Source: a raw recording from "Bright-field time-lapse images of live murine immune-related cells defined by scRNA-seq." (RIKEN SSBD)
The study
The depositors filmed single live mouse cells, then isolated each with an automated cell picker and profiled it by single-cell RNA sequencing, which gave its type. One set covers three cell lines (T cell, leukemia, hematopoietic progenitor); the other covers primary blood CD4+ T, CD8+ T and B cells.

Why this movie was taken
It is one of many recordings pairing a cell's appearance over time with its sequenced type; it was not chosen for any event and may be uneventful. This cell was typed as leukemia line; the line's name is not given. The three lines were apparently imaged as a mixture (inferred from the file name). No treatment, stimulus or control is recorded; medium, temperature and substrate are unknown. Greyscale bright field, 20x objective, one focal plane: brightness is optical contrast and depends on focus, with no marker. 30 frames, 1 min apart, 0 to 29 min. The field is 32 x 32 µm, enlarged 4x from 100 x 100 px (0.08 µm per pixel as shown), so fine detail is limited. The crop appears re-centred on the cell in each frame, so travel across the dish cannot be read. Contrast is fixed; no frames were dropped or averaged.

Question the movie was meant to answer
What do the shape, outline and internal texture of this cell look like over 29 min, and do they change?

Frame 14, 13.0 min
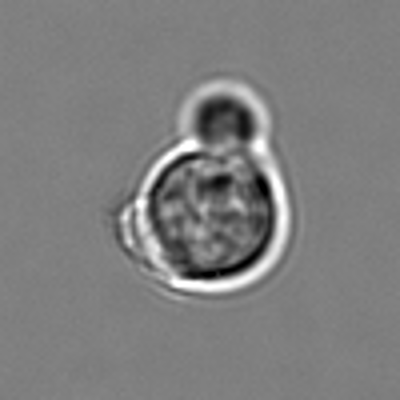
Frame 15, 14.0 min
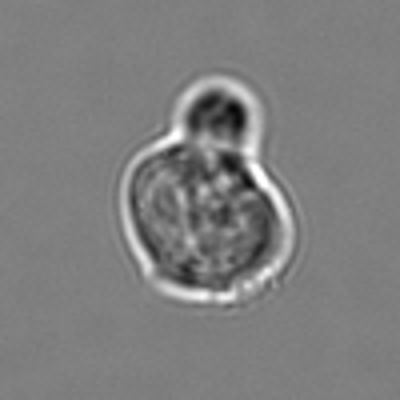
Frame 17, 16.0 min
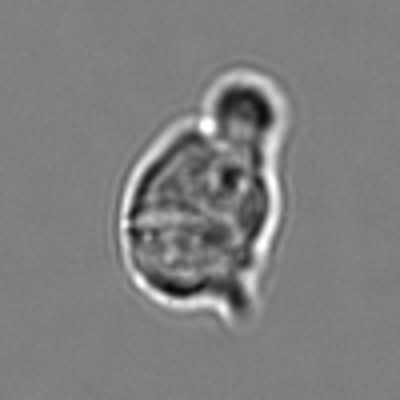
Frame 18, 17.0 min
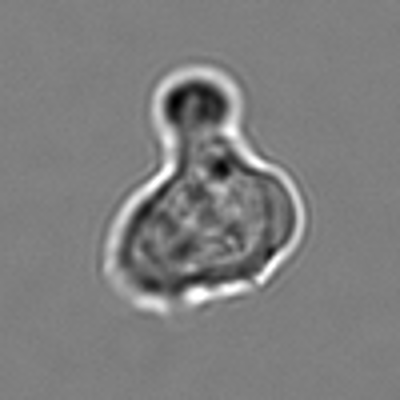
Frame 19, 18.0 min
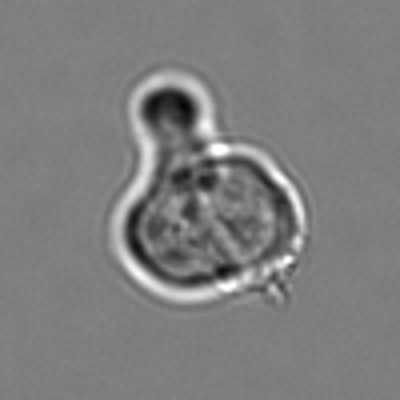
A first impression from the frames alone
The protruding site may sweep round the margin in one direction instead of hopping at random. Seen: a layered fan stands on one flank at 13 min. Ruffles lie lower on that flank at 15 min, a projection stands at the far end at 16 min, a spiky margin at the next corner at 18 min, a cap on the opposite flank at 19 min and a pointed sheet there at 20 min. Read in order, this is roughly half a turn in 7 min, while the lobe's direction changes far less. The notes treat these as separate changing sites. Known: laterally travelling actin waves occur at the margin of other cell types. Inference: one excitable actin wave or a steering front may link these protrusions. Against it, ruffles at 14 min sit ahead of the sequence on the far side, and 1 min sampling could link independent events.

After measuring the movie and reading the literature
Ruffles shift round one leukemia cell's edge
In one mouse leukemia cell the average position of the thin, ruffled edge moved half-way round the cell over seven minutes and swung back in two, but a direct test did not show that any single ruffle travelled round the edge.

The proposed sweep fails the test it most needs. If one protrusion travelled round the margin, each minute's edge profile should match the next after a shift in the same direction. Only 2 of 7 steps between 13 and 20 min shift that way, and the sum runs the other way. The same test finds what can be seen: a shift at 18-19 min and a cap that stays put at 19-20 min. A decisive test, F-actin imaged every few seconds, cannot be run here.

What remains is a drift of the average. The cell has a dark rounded lobe at one end and thin, ruffled margin elsewhere. I located the thin margin by loss of the smooth bright rim. Its mean angle moves 183 degrees from the left flank, past the far end, to just above the right flank, with 87% of the path in one direction, while the lobe stays at 252-300 degrees. Leaving out any one frame does not remove it, and it is uncommon in shuffled movies under nine rim settings and a roughness measure (p at or below 0.047).

But this is one stretch of one cell, picked by eye. Three or four sites coexist at 14-17 min, so averaging could have produced much of the smoothness. Following the strongest site cuts directedness to 0.46, and radial reach shows no track. A front that merely wanders with memory gives such windows with probability 0.002-0.15. The mean moves the opposite way just before and swings back in two minutes just after.

The best account is that ruffles re-form at changing places, mostly away from a uropod-like lobe, with weak memory. The averaged front lies within 90 degrees of the opposite pole in 28 of 30 frames here and 30 of 30 in a sibling of the same shape; by the strongest site the counts are 23 (no better than chance) and 29. The sibling shows no memory relative to its lobe (p 0.47), and whether it shows similar swings depends on the measure. None of four cells without a lobe has such a window, but they seldom protrude this way.

Untested: actin, uropod identity, crawling and steering, since re-centring removed travel. The record has no analysis and no associated paper was found. The nearest opened paper shows ruffle zones alternating sides before turns in microglia, listed as not propagating. An uncontrolled example in a mouse leukemia line is all that is left as new.

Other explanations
1. Independent sites that start and die in place, joined across 1 min gaps: about 0.27. For: 3-4 sites at once at 14-17 min, edge profiles shift the proposed way in only 2 of 7 steps, no radial-reach track. Against: step memory, fewer reversals than shuffled, persistence of the right-hand cap 19-20 min.
2. One laterally travelling actin wave: about 0.05. For: directed mean under most settings; one well-matched step, 18-19 min. Against: the direct travel test, several sites at once, quick swing back. Needs F-actin at a few seconds per frame; cannot be run here.
3. Analysis or image effect: about 0.08. Averaging several sites smooths the track and choosing the window inflates it. Rolling is opposed by the steady lobe; frame repeats were excluded.

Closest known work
Nearest: PMC6705860 (opened at passages). Crawling microglia show alternating active zones of peripheral ruffles at the front that set the next turn, with turns about every 2 min; it likens them to lateral membrane waves. Same: ruffle zones changing side in an immune cell. Differs: microglia, phase imaging and 15 s tracking; its table lists the peripheral ruffles as without propagation. Left as new: only an uncontrolled example in a mouse leukemia line.
PMC3305346 (opened at passages): in Dictyostelium protrusive activity moves laterally and zig-zags; curvature waves run front to back on alternating sides at about 11 or 35 um/min. Differs: organism, seconds-scale sampling, route.
PMC9763939 (opened at passages): confined human B-leukemia lines are polarised with pronounced uropods and migrate. Differs: human, confined; no angular tracking of the front in the passages read.
PMC5762918 (not opened, abstract only): fast travelling cortical waves in immune cells, not edge protrusions.
PMC7010256 (not opened): chronic lymphocytic leukemia cells adopt leading-edge/uropod polarity.

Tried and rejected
Profile-to-profile travel: 2 of 7 steps the right way. Radial reach: net 187 over 543 degrees, p 0.44, dominated by body shape. Strongest site: directedness 0.46. Whole-movie net turn: p 0.62, low power. Sibling lab-frame sweeps rejected as repeats because the lobe turned too. My earlier statement that the sibling shows no large turn relative to its lobe held only for the rim measure and is corrected. The lobe detector probably failed in one sibling frame (21 min).

